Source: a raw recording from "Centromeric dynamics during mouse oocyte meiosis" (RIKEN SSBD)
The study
Confocal time-lapses of mouse oocytes in meiosis, on SUMO, PIAS ligases, Sgo2 and PP2A at centromeres, and on centromeric cohesion.

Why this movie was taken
It is one of several recordings of oocytes expressing dominant-negative PIAS tethered to kinetochores through a Rec8 fragment (by its name cleavable here, non-cleavable in companion movies), presumably to compare the two tethers; the record does not state the purpose. This oocyte expresses mNeonGreen-PIAS(dn)-Rec8f-CENP-C. Left panel: fluorescence, a maximum projection of 10 planes 2.6 µm apart; green is mNeonGreen on the fusion, magenta is H2B-mCherry (chromosomes). Right panel: transmitted light, middle plane only. 0.119 µm per pixel, field 30 µm. 161 frames, about 5.86 min apart, 0 to 937.1 min; no clock is printed. The meiotic stage at the first frame, the mouse strain and any drug treatment are not recorded. Whole-field jumps are probably the microscope re-centring on the chromosomes. Images are smoothed, gamma 0.8, with fixed contrast per channel, so a weak channel may show mostly background. Bleaching is uncorrected; 2 missing frames are black. The recording was not chosen for what it shows and may be uneventful.

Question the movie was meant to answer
Where is the tethered fusion over time, and how do the chromosomes behave in an oocyte expressing it?

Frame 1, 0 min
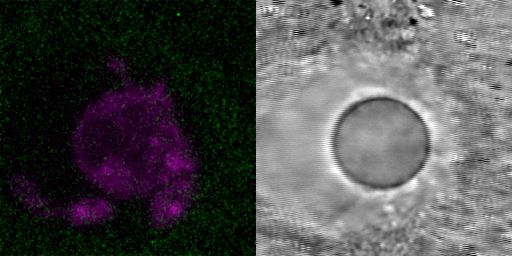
This is a fully grown mouse oocyte still in prophase I arrest, with its nucleus (germinal vesicle) apparently intact. Transmitted light shows a smooth nucleoplasm against granular cytoplasm, and within it one compact, spherical nucleolus about 11 µm across. H2B-mCherry outlines a rim of chromatin around this nucleolus, with brighter clumps and strands extending from it. That resembles the "surrounded nucleolus" arrangement, which in other work accompanies transcriptional silencing and competence to resume meiosis. No individual bivalents have condensed.

On resumption, CDK1 activation normally breaks down the envelope, chromosomes condense, and a spindle aligns the bivalents. At anaphase I, separase cleaves the cohesin subunit Rec8 along chromosome arms and homologues part, while Sgo2-PP2A keeps centromeric Rec8 dephosphorylated and resistant, holding sister chromatids together until meiosis II.

The fusion uses CENP-C to place dominant-negative PIAS at kinetochores, presumably to block local SUMO ligase activity. If the Rec8 linker is cleavable, separase should free the mNeonGreen-PIAS portion around anaphase I, so loss of kinetochore signal could report cleavage.

For now mNeonGreen forms no centromeric foci. Its faint diffuse signal is clearly weaker over the nucleus than in the surrounding cytoplasm, so the oocyte already makes some fusion but probably keeps most of it out of the nucleus.

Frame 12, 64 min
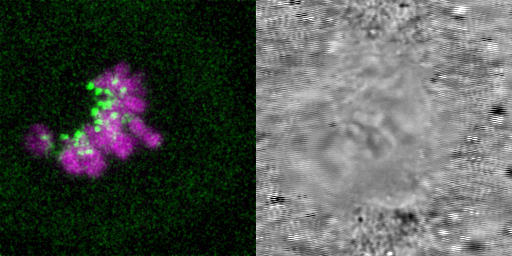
The oocyte has resumed meiosis, and the nuclear envelope has very probably broken down around 35-41 min. The nucleolus is still sharply outlined at 29 min, is rough and only about 7 µm across at 35 min, and is gone at 41 min, so it is dismantled within about 12 min, as expected when CDK1 activity rises. Its chromatin shell contracts with it, then collapses and condenses into thick, rod-like chromosomes, presumably bivalents, now packed together with one outlier.

The fusion first appears on chromosomes at 41 min, as a few foci, and brightens strongly by 53 min. Until 35 min its diffuse signal stays about half as strong over the nucleus as in the cytoplasm, and by 41 min that contrast is gone around the chromosomes. Envelope breakdown therefore probably lets a cytoplasmic pool reach centromeres, where CENP-C docks it; rising expression could also contribute.

Elongated patches at 53 min become rounder, more distinct foci by 64 min, mostly along one face of the mass with arms pointing away. This polarity may reflect earlier centromere clustering or early microtubule pulling; microtubules are unlabelled.

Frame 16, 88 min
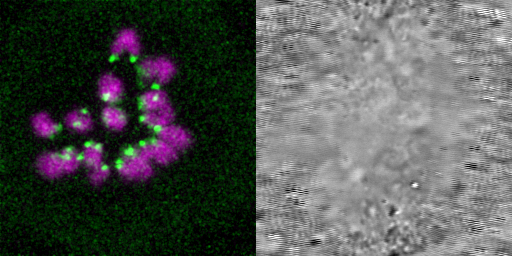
Prometaphase is under way: the oocyte is pulling its chromosome clump apart into separate bivalents. The mass is still compact at 70 min, its arms splay by 76 min, and by 82-88 min the chromosomes form an open, hollow arrangement up to about 19 µm across, with some bivalents still touching and a few inside it. Most fusion foci lie on the inner sides, with arms pointing outward.

In other mouse oocytes, microtubules growing from many organizing centers form a ball after envelope breakdown, and chromosomes move onto its surface before forming an equatorial belt. This layout fits that, probably with kinetochores engaging microtubules while chromokinesins push arms outward. It favors microtubule forces over residual clustering, though microtubules remain unlabelled.

One V-shaped bivalent carries a focus at each tip, probably its two homologous centromeres; they separate from about 1.7 to 2.4 µm, although rotation could contribute. The fusion remains concentrated at centromeres, with no sign of release, and has not blocked this early individualization.

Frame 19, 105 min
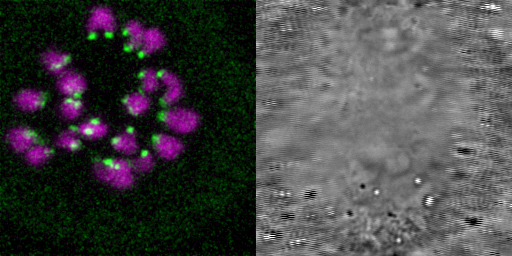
The oocyte keeps spreading its bivalents. The chromosome array widens from about 19 to 22-23 µm and stays hollow, and the connected mass that lined one side at 88 min resolves into separate bodies by 100-105 min. Roughly 18-20 can now be counted, close to the 20 bivalents expected in mouse, so individualization is nearly complete about 65-70 min after envelope breakdown. Steady outward spread fits an enlarging microtubule ball carrying chromosomes on its surface, though microtubules are unlabelled.

Peripheral bivalents still mostly point their fusion-marked centromeres inward and their arms outward. Those seen inside the ring may lie above or below it in this projection. There is no equatorial belt or common axis yet, so sustained bipolar tension is unlikely.

The V-shaped bivalent supports this: its foci are now about 2 µm apart, so the earlier increase to 2.4 µm was probably rotation or transient pulling rather than lasting stretch. The fusion remains centromeric, as expected with separase inactive.

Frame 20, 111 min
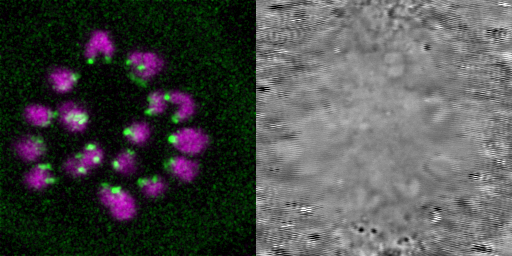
The oocyte's outward spread of bivalents pauses in this step. The array stays about 22-23 µm across and hollow, but under 6 min is too short to tell a brief pause from a true limit to the presumed microtubule ball. Bivalents still move and turn individually. Two on one inner flank and a pair near the V-shaped bivalent, separate at 105 min, now overlap in projection, leaving about 16 distinguishable bodies. That is crowding along the viewing axis or brief contact, not loss of chromosomes.

Several fusion foci change shape: one beside the upper pair is drawn into a faint streak, while those on the inner-flank bivalents look striped. Microtubules may be tugging on these centromeres, but movement between optical planes would give the same smears. The V-shaped bivalent holds its two foci about 2 µm apart, and a neighboring C-shaped bivalent stays at about 3 µm, so neither shows added stretch. Most centromeres still face inward without a common axis, and the fusion remains on them.

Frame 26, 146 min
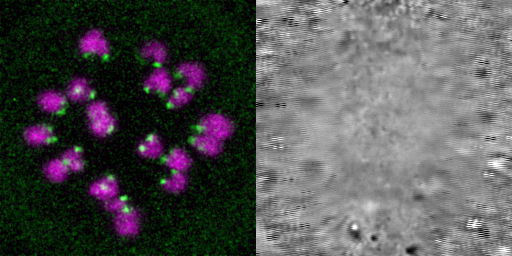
The oocyte is still in prometaphase. Its bivalents keep reshuffling individually within a hollow array that grows only slightly, from about 23 to 24-25 µm. Four bivalents gather on the upper flank and others line up in short chains, while gaps open elsewhere. Local regrouping without a shared direction suggests that kinetochore attachments are still weak or short-lived and no spindle axis has formed.

About 18-20 bodies can be distinguished again, supporting overlap as the cause of the lower count at 111 min. The streaked focus there became compact within 6 min, so it reflected either a brief tug or movement between planes.

Most visible centromeres still face inward. The V-shaped bivalent's foci stay about 2 µm apart, and the C-shaped bivalent's go from about 3 to 2 µm, so neither shows bipolar stretch. The fusion remains on centromeres. Many foci look fainter than at 117 min, probably from bleaching or depth changes; with homologues still paired, separase cleavage is an unlikely cause.

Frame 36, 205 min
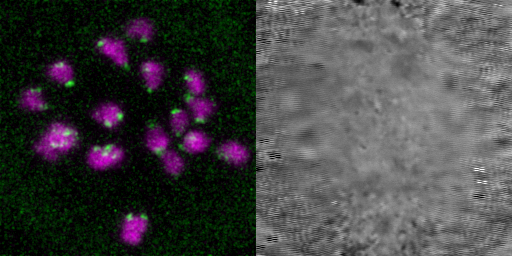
The oocyte remains in prometaphase about 165 min after envelope breakdown, still without an equatorial belt. Its bivalents regroup into short chains and separate again. The widest extent rises from about 24-25 to 27 µm, mainly because two bivalents move outward. One leaves a chain between 176 and 187 min and ends isolated, its two fusion foci still facing inward. Microtubules probably carry such bivalents outward, though weak attachment or spreading of the whole array could leave the same gaps.

The new feature is a bivalent near the upper edge with foci at opposite ends, about 4 µm apart, against roughly 2-3 µm for it and its neighbor earlier. Another nearby holds foci at opposite ends at 193 and 205 min, about 3 µm apart. These may be first, transient bipolar attachments, but rotation could contribute and their axes differ.

About 16 bodies are distinguishable; larger ones probably overlap. The fusion remains centromeric, though many foci look dimmer, most likely from bleaching or depth, since no homologue separation is evident.

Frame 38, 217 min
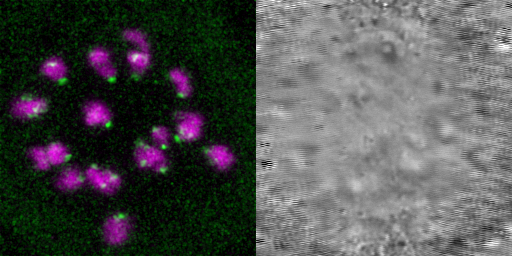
The oocyte is still in prometaphase, but more of its bivalents probably now have homologous kinetochores engaged in opposite directions. Along the upper flank, three neighbors carry fusion foci on opposite sides, one outward and one inward. The long one keeps them about 3.8 µm apart at 211 min. By 217 min it has narrowed toward a bright inner focus, as if pulled there, while its outer focus has faded, so its span is no longer certain. The other two hold steady at about 2.3-2.6 µm, without progressive stretch. A small bivalent across the array has a similar tilt, a weak hint of a shared axis, although rotation or chance could produce it.

Many other bivalents still face centromeres inward. There is no belt, and the array stays about 26-27 µm wide. The large bodies at 205 min resolve into pairs by 211 min, confirming overlap. Some dim foci regain brightness, pointing to depth changes rather than loss of the fusion.

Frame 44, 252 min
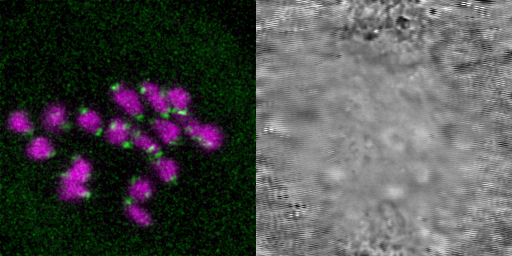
The oocyte is probably turning its microtubule ball into a bipolar spindle, about 210 min after envelope breakdown, a plausible time for this in mouse. The hollow array flattens, from about 25 to 17 µm in one direction while staying about 25 µm across in the other, and bivalents fill much of its center, most clearly after 234 min.

Several bivalents now share a tilt, with fusion foci at opposite ends. One upper-flank bivalent lengthens from about 3.5 to 4.5 µm between foci and holds that from 240 to 252 min; its neighbor goes from about 2.3 to 3.1 µm. This sustained, parallel stretch strengthens the shared axis hinted at by 217 min and suggests homologous kinetochores pulled toward opposite poles, with chiasmata resisting. Rotation alone would hardly align so many.

The belt is incomplete: bivalents still trail at both sides, around a remaining gap. The long bivalent's faded outer focus is back by 223 min, so the fusion was not lost there. It remains centromeric and has not prevented apparent biorientation.

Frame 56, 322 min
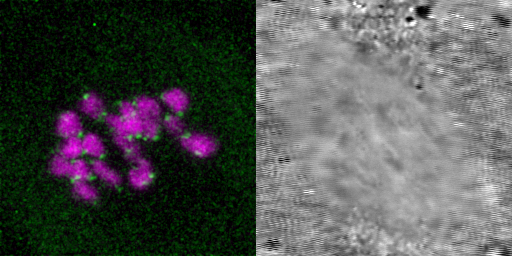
The oocyte is drawing its bivalents together, as expected when a bipolar spindle moves chromosomes toward an equatorial belt, but congression is still incomplete about 280 min after envelope breakdown. The array shrinks from about 25 to 20 µm in its longer dimension, fastest around 287-299 min, and from about 17 to 13 µm across. Bivalents close the gap on one side and crowd at the center, where overlap prevents a reliable count.

Several bivalents keep the shared tilt. One thin rod holds it from 264 to 322 min at about 4-5 µm long, which fits sustained bipolar pulling, although its fainter end focus is not always visible. Streaks in transmitted light run roughly the same way through the organelle-poor zone, but several coincide with chromosomes, so they may be unlabelled views of the bivalents rather than spindle fibers. By 322 min, several fusion foci line one edge of the central cluster, suggesting kinetochores facing a common pole.

Outlying bivalents remain, perhaps with unstable attachments. No homologues separate, and the fusion stays centromeric, giving no sign of separase activity.

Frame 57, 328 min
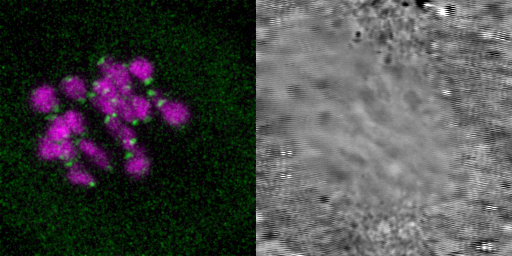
The oocyte is still congressing its bivalents, and more of them now appear pulled between opposite poles. The thin rod keeps its tilt and now shows a fusion focus at each end, about 4.8 µm apart. The bivalent beside it has foci at both ends, about 3.6 µm apart, and another slim one leading out of the central cluster probably spans about 4 µm. All run nearly parallel, which strengthens the case for a bipolar spindle stretching bivalents against their chiasmata; the transmitted-light streaks partly overlie these chromosomes and so are not independent evidence for it.

The central cluster loosens in under 6 min, and the row of foci along its edge at 322 min breaks up. That row was therefore weak evidence for kinetochores facing one pole. A bivalent on the outer edge shifts about 2-3 µm farther from the cluster, and its bright focus now faces inward, perhaps through reattachment, though rotation could explain it. Other outliers also point centromeres inward, so alignment remains incomplete. The fusion stays centromeric, with homologues still paired.

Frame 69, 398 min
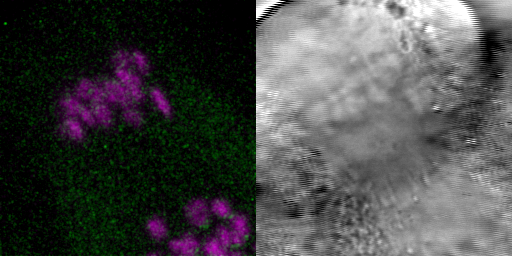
The oocyte finishes congressing its bivalents on one bipolar axis and then enters anaphase I. Through 387 min many bivalents become slim, parallel rods, about 4-6 µm long, clearest at 351 and 387 min, several with the fusion at their tips, as expected when poleward pulling stretches bivalents against their chiasmata. After 363 min the array tightens from about 18 to 16 µm, forming a broad, oblique band across this axis. One outlier moves out and back, lying apart at 363 min and touching the band by 387 min, perhaps as its attachments are corrected.

At 392 min the band abruptly broadens to about 20 µm and breaks into some 25 smaller bodies, more than the 20 bivalents expected, so homologues are probably starting to part. By 398 min two chromosome groups lie about 20 µm apart, roughly along the rod axis. This is very probably anaphase I: separase has cleaved Rec8 along the arms, and the spindle is carrying homologue sets apart.

The fusion is still on centromeres at 392 min, but hardly stands out in either group at 398 min. Rapid release by separase is possible, although H2B is also dimmer in that frame, so depth contributes, and one group is only partly in view.

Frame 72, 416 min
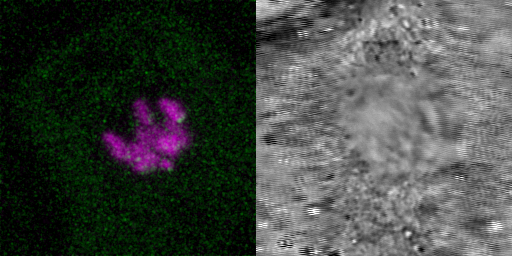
The oocyte is completing anaphase I: its two homologue sets move apart from about 20 µm at 398 min to 25 µm at 404 min and about 29 µm at 410 min, after which the distant set leaves the field. That set lies beyond most of the diffuse fusion haze, and a cell boundary appears near it at 404 min, so it is probably being carried into the forming first polar body. Separation of about 5 µm per frame along the former bivalent axis fits spindle-driven segregation.

The retained set goes from a rosette of rounded bodies at 404 min to a compact cluster about 10 µm across by 416 min. Three chromosome arms trail toward the departing set, while faint fusion foci lie mostly on the opposite, leading side, as expected when kinetochores are pulled poleward. The surrounding organelle-poor zone is probably the spindle.

The fusion has dimmed sharply on these chromosomes. At 404-416 min the brightest foci keep only about a third of the contrast they had at 387 min, although H2B brightness in the retained set is nearly back to its metaphase level. That drop at segregation fits separase cutting part of the Rec8 linkers, but splitting of the foci, movement and depth could contribute. The remaining foci show that release is not complete.

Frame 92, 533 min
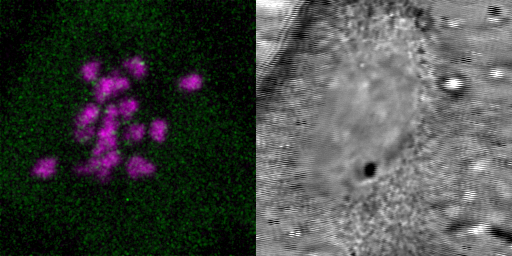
The oocyte finishes meiosis I and begins meiosis II. Its retained homologue set compacts into a curved bar about 9-10 µm long by 433 min. Fusion foci still line the side facing away from the partner, and an organelle-poor zone, probably the central spindle remnant, lies toward the cortex. Faint chromatin beyond the cell edge at 480-515 min is probably the polar body's.

From about 492 min the bar abruptly loosens, and by 533 min about 15 bodies are scattered over 20 µm, within the organelle-poor zone. This fits prometaphase II, with some overlap among the expected 20 dyads. Premature sister separation cannot be excluded, though the count gives no support.

From 422 to 480 min the brightest foci hold about half the contrast they had in late meiosis I, partly because tight packing stacks them in projection. They weaken from about 486 min, before the bar has opened fully, and are faint by 533 min. In other mouse oocytes, Sgo2 protects Rec8 at the centromere core only until late telophase I, when it is cleaved (PMC8629431), so a second round of linker cleavage is conceivable here. Unstacking, bleaching or depth would look similar.

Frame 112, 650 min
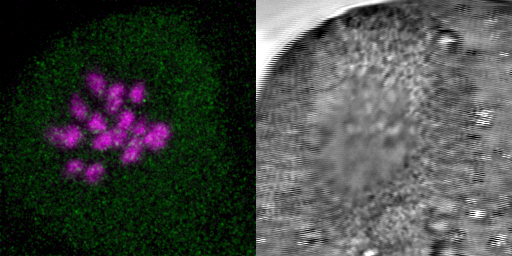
The oocyte gathers its chromosomes early in meiosis II but has not formed a recognizable metaphase plate, roughly 250 min after the presumed anaphase I. The array shrinks from about 20 to 14 µm by 592 min as outlying chromosomes join it, then plateaus at about 13-15 µm, still inside the organelle-poor zone that is probably the spindle. Congression may be stalled by weak attachments, but a plate viewed along the spindle axis would also look like a rosette. Several chromosomes share a tilt at 592-609 min, weakly suggesting bipolar tension, but this is not sustained.

About 18 compact bodies are distinguishable at 551 min, close to the expected 20 dyads. That weakens the idea of widespread sister separation; lower counts later probably reflect overlap.

Faint fusion specks remain on some chromosomes, barely above the noise, so some centromeric fusion probably persists. Bleaching, gradual dissociation or earlier partial cleavage could explain the weakness. Diffuse mNeonGreen in the cytoplasm cannot distinguish freed from unbound fusion.

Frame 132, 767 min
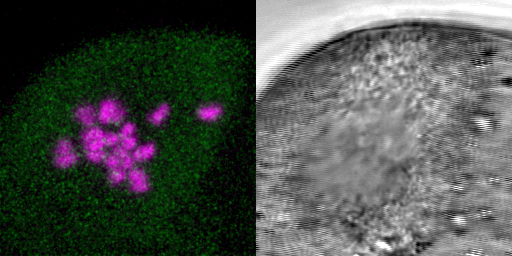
The oocyte is still trying to align its meiosis II chromosomes, and alignment is unstable. Individual chromosomes leave and rejoin the group: one lies apart at 709 min but none does so on that side by 726 min. From 750 min another moves outward, and its gap from its nearest neighbor grows from about 4 to 6 µm. By 767 min it lies beyond the organelle-poor zone, stretching the array to about 20 µm, while most of the others pack into a clump about 11 µm across.

That clump is roughly an oblique band, with stragglers on either side. This could be a poorly formed plate with chromosomes displaced toward opposite poles, probably through incorrect or lost attachments; without labelled microtubules, the axis remains a guess. The outlier is similar in size to its neighbors, and about 16-18 bodies are countable at 709 min, so widespread sister separation still lacks support, though a single separated chromatid cannot be excluded.

The fusion is faint, but specks remain several times more frequent on chromosomes than in the nearby cytoplasm, so a small part probably stays at centromeres. Individual specks are too weak to assign to particular kinetochores, and bleaching remains a possible cause of the weakness.

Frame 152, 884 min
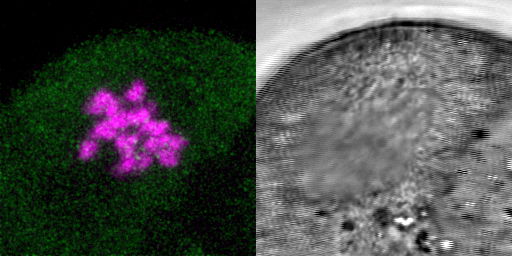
The oocyte recaptures its outlying meiosis II chromosomes, but still forms no clear metaphase plate. The chromosome that lay apart at 767 min closes its gap to its neighbor from about 6 to 3.6 µm by 785 min and 2-2.5 µm by 808 min, then both join the group by 884 min. Another, isolated on the opposite side at 808 min, is no longer apart by 826 min. The array tightens from about 20 to 13 µm, mostly after 808 min, and lies within the organelle-poor zone. Recovery from both sides suggests that attachments were being corrected rather than permanently lost.

The group opens at 843 min, becomes ring-like at 867 min and is irregular again at 884 min. A belt viewed partly end-on could contribute, but alignment probably remains unstable. Sisters do not visibly separate, although overlap prevents a reliable count.

A fusion speck lies on the inward side of the returning chromosome at 826 and 843 min, and faint specks mark others. Some centromeric fusion therefore probably persists, making complete loss less likely.

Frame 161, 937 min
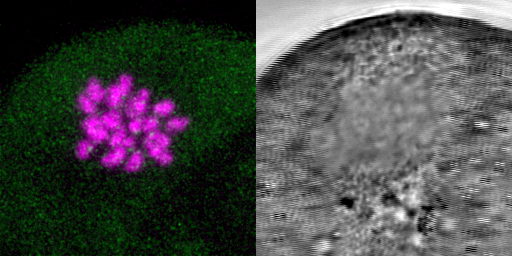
The oocyte remains in meiosis II with its chromosomes gathered but not in a recognizable plate, about 540 min after anaphase I. The array stays about 12-13 µm across, briefly more compact around 914 min, while individual chromosomes shift continually. The small outlying one at 890 min has rejoined the group by 902 min. By 937 min the array is a rosette, with many peripheral chromosomes pointing outward. This fits a plate viewed along the spindle axis, and the rounder organelle-poor zone agrees, but unstable congression would look similar.

About 17-19 bodies are distinguishable, near the expected 20 dyads, so widespread sister separation still lacks support. No anaphase II begins; unfertilized oocytes normally arrest at metaphase II, with separase inhibited.

Faint fusion specks recur, including one at the inner edge of a peripheral chromosome at 937 min, and they stay several times more frequent on chromosomes than in the nearby cytoplasm. A small amount of centromeric fusion therefore probably persists. The brightest foci keep only about a quarter of their late meiosis I contrast, a loss that cleavage, bleaching and a brighter cytoplasm could all share.

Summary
The oocyte resumes meiosis from prophase I arrest. Its nucleolus dismantles between about 29 and 41 min, and the nuclear envelope very probably breaks down around 35-41 min. The chromatin condenses into bivalents, and the CENP-C-directed fusion appears on their centromeres from 41 min. By 105 min the bivalents have individualized and spread into a hollow array, probably on a microtubule ball, with most centromeres facing inward. From about 217-252 min some stretch along a shared axis, as expected when a bipolar spindle pulls homologous kinetochores against their chiasmata. By 387 min they form a broad band. At 392 min it breaks into more than 20 bodies, and from 398 min two homologue sets move apart in anaphase I, with fusion foci leading in the retained set by 416 min. That set forms a compact bar by 433 min, loosens from about 492 min and scatters by 533 min. Through meiosis II the chromosomes gather and stray repeatedly, ending as a rosette at 937 min without anaphase II. Microtubules are unlabelled, so the spindle is inferred.

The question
The movie answers most of it. Before envelope breakdown the fusion is diffuse and mostly cytoplasmic; from 41 min it is centromeric throughout prometaphase I, fading slowly. At anaphase I the contrast of its brightest foci falls abruptly, from about 50 at 387 min to 16-18 at 404-416 min in the same units, then holds at about half the metaphase level until 480 min. Two other oocytes with the cleavable tether lose roughly 55-75% at this step, while two with the non-cleavable tether lose about 10-30%. That favors separase releasing part of the fusion, but it rests on three oocytes against two, without bleaching correction. The later weakening into meiosis II also occurs in a non-cleavable oocyte, so it need not be cleavage. Specks remain several times more frequent on chromosomes than in cytoplasm through 937 min, so release is incomplete. The chromosomes individualize, probably biorient and separate at anaphase I, but show no clear metaphase II plate. Widespread sister separation lacks support, as 17-19 bodies remain at 937 min. No oocyte without the fusion is available here, so no effect on chromosome behavior can be assigned to it.

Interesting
1. The fusion reaches centromeres only around envelope breakdown. Before then its diffuse signal is about half as strong over the nucleus as in the cytoplasm, here and in three companion oocytes, so nuclear exclusion is likely (fairly confident), though rising expression could contribute. Adding a nuclear localization signal during prophase arrest would test whether centromeres could bind it earlier.

2. The fusion drops at anaphase I but does not disappear. Partial linker cleavage is the favored reading (moderate confidence). In other mouse oocytes Sgo2 protects Rec8 at the centromere core during anaphase I, and it is then cleaved by late telophase I (PMC8629431); similar protection might explain the remainder, though rebinding or inefficient cleavage would look alike. Bleaching-corrected intensities in more oocytes with each tether, with and without Sgo2 depletion, would test it.

3. Meiosis II chromosomes loosen and repeatedly leave and rejoin the group (709-826 min). Attachments may be unstable, perhaps because SUMO ligase activity is blocked. The wandering is clear, but its cause is not. Two other cleavable-tether oocytes end with their chromosomes in a band, so a plate can form with this fusion, and an end-on plate could explain the final rosette here. Labelled microtubules, cold-stable attachment assays, sister-centromere counts in spreads and an oocyte expressing the tether without PIAS would help.

